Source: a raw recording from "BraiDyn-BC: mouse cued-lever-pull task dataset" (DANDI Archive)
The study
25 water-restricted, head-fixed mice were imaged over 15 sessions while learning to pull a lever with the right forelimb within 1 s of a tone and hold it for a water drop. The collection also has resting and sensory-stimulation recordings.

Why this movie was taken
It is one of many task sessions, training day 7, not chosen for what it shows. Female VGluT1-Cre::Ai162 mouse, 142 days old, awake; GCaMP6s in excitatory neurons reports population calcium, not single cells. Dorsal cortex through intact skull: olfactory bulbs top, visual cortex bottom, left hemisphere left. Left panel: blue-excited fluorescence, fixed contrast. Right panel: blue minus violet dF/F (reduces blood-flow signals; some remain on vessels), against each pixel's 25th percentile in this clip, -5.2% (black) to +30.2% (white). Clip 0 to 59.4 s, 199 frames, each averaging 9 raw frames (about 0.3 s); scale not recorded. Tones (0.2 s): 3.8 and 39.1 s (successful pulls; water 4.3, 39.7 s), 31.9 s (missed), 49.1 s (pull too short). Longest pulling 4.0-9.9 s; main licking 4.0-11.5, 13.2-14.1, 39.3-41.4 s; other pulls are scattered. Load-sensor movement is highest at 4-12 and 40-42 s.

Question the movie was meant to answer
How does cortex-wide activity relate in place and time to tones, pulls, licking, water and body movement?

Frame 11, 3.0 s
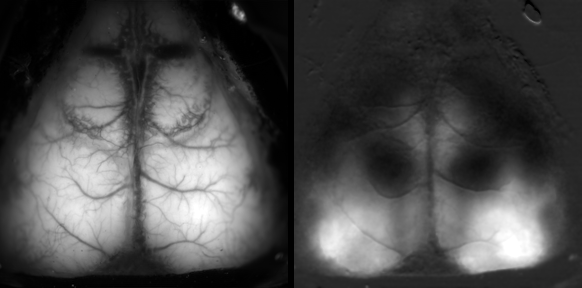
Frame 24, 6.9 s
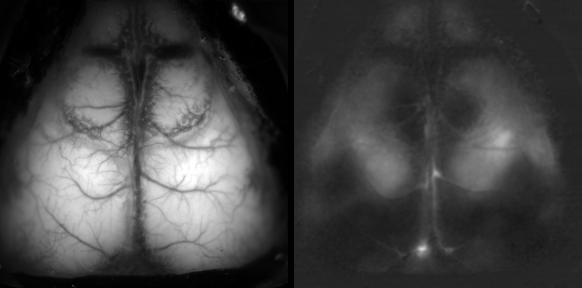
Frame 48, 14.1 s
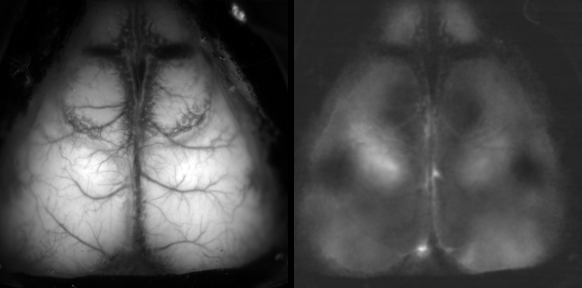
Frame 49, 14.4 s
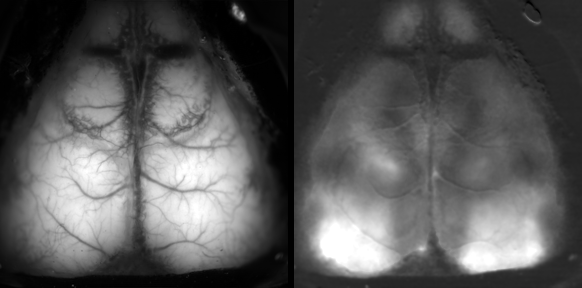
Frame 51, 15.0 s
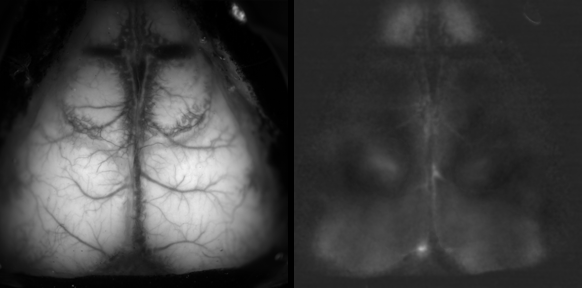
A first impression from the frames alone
Abrupt bilateral visual volleys repeatedly coincide with the same tiny brain shift, often without tone, pull or lick. Seen: within one 0.3 s frame both visual regions go from low or moderate signal to near the top of the range, while relief-like shading appears along the right skull edge, showing a slight shift. Limb ovals are often at their lowest (3.0, 57.6, 58.8 s) but not at 14.4 s. Uncorrected fluorescence also rises, and the signal fills areas with a retrosplenial border, which shift alone does not explain. Inference: a blink, saccade, twitch or arousal event may link movement and firing. Established: saccades can drive mouse visual cortex partly through the pulvinar (PMC9534749). The background does not explain such strong visual events in a tone-lever task.

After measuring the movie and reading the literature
Visual bursts fool software into shifting the image
Brief bursts of activity in both visual cortices come with a tiny apparent brain shift, but the shift is almost certainly added by the image-alignment software, which mistakes the brightening back of the brain for movement.

The frames before alignment were not available, so the aligner was not caught in the act; nor was eye video, so the cause of the visual bursts is untested. Within those limits the first reader's observation holds and its inference, that something the animal does links movement and firing, is not supported.

The bursts are calcium signals. Nine times in a minute both visual regions rise by at least 10 points within a 0.3 s frame, with weaker retrosplenial and medial frontal activity. They barely change when frames are re-aligned to blood vessels.

The shift is measurable too: the vessel pattern moves up by about 0.2-0.25 pixel in the five named frames. But cement and a glint outside the brain move with it, and its size follows where activity is, not how large the burst is. At frame 81, with the front of the cortex also active, it is only 0.055 pixel; during licking the image moves the other way.

That points to the authors' alignment step, which registered each blue frame rigidly to the average blue image. When the back of the brain brightens, cross-correlation reads this as downward displacement and pushes the frame up. I put each burst's activity on a motionless image and aligned it. The resulting shift matches the observed one within 0.06 pixel in 33 of 33 bursts from six movies and four mice, including the three with no upward shift. Over all frames the match is r 0.82-0.94, far above shifted controls. The delivered frames satisfy the correlation criterion to about 0.02 pixel while their vessels do not.

Against this reading: 11-32% of the vertical variance is unexplained and 17 of 1,194 frames miss by more than 0.06 pixel. Horizontal shifts are unexplained in three movies, so small real motion may remain. The account also needs amplitude-weighted correlation, since phase-only correlation gives no bias.

So the likely order is activity, then software, then apparent movement. fMRI has the same known problem; what is left as new is only this instance in widefield calcium imaging. The cost to visual dF/F at the bursts is 0.7 points or less.

What drives the bursts is open. They occur at rest before training. Their excess away from tones, pulls and licks is not clear (6 of 9 against 3.8 expected, p 0.10). Low body movement shows a pooled trend (p 0.025) that two movies contradict, and one other mouse shows pull-clustering (6 of 10, p 0.02) that this movie lacks. The dataset's eye video could decide.

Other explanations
FOR THE SHIFT
(a) Real head or brain movement linked to a blink or twitch (about 0.04 as the main cause). Against: rim and glint move with the brain; delivered frames sit at the correlation optimum; size and sign follow where activity is, 33 of 33 volleys. Low load at volleys is weak evidence: pooled rank 0.42 vs 0.50, p 0.025, main movie p 0.017, but the rest movie (0.61) and GC#122 (0.54) go the other way. For: small horizontal residuals could be real motion.
(b) The shift makes the visual signal (below 0.01). Against: expected effect about 1% or less; re-registration leaves the peaks.

FOR THE VOLLEYS (my estimates; none tested directly)
(c) Spontaneous bilateral visual-retrosplenial activity in quiet wakefulness (about 0.45). For: present at rest before training. Against: no arousal measure; low-load trend inconsistent.
(d) Saccade, blink or other eye event, including light reaching the eye (about 0.35). For: V1 responds to saccades even with the eyes silenced. Against: published head-fixed rate 3.1 per minute vs 9 here. Eye video not supplied.
(e) Lever-pull or movement drive (about 0.15 as a general cause). For: in GC#63 10 of 10 volleys fall within 0.6 s of an event, 6 of 10 within 0.4 s of a pull onset (null 2.38, p 0.02). Against: 2 of 9 in this movie (null 2.19), 0 of 4 in GC#61, 0 of 1 on day 5.
(f) Epileptiform events of GCaMP6 lines (about 0.05): large, brief, >10% dF/F. The authors report none in these mice, but I could not see that figure.

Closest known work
Nearest: PMC12247554 (opened at passages): resting fMRI global activity biases registration motion estimates, traced to front-back and top-bottom asymmetry of the activity map; it cites Freire & Mangin 2001 and Freire et al. 2002 for task activations (not opened). Same: asymmetric activity makes spurious displacement. Differs: human fMRI. Left as new: only the instance, in mouse widefield calcium imaging and this dataset, event by event against vessels.
PMC6510533 (opened at passages): bilateral ongoing cortical activity without stimulus or overt behaviour. Differs: no discrete volleys in the passages read; V1m less bilateral.
PMC12894671 (opened at passages): spontaneous 5-Hz bouts in V1; visually evoked ones co-occur in retrosplenial cortex. Differs: voltage imaging; 0.3 s frames cannot show 5 Hz.
PMC9534749 (opened): saccades drive V1 with and without retinal input. Differs: cellular recording; no eye data here.
PMC5604087 (opened at passages): epileptiform GCaMP6 events.
PMC9142688 (abstract only): registration in two-photon imaging.

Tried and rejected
Real head motion as main cause: rejected. Shift creating the visual signal: rejected. Circularity of the prediction: rejected, wrong sign, one simulated shift. Phase-only correlation as the aligner: gives no bias. Volley-pull locking in this movie: none. Volleys avoiding events in this movie: not clear, p 0.10 at 0.6 s.

Could the movie's making have produced it? The 9-frame averaging, 8-bit display and excerpting are not the cause: the shift is in the left panel, which has no baseline, and is reproduced from activity alone. The authors' own pre-processing (registration before the 9-frame averaging) is the likely source. Averaging hides 30 Hz timing and blurs any step size. The clip percentile baseline sets dF/F values, but not the shift.

Not available: unregistered frames, displacement vectors, violet-only traces, eye video. Searches for a widefield report of this bias found none; these are limited title and abstract searches.

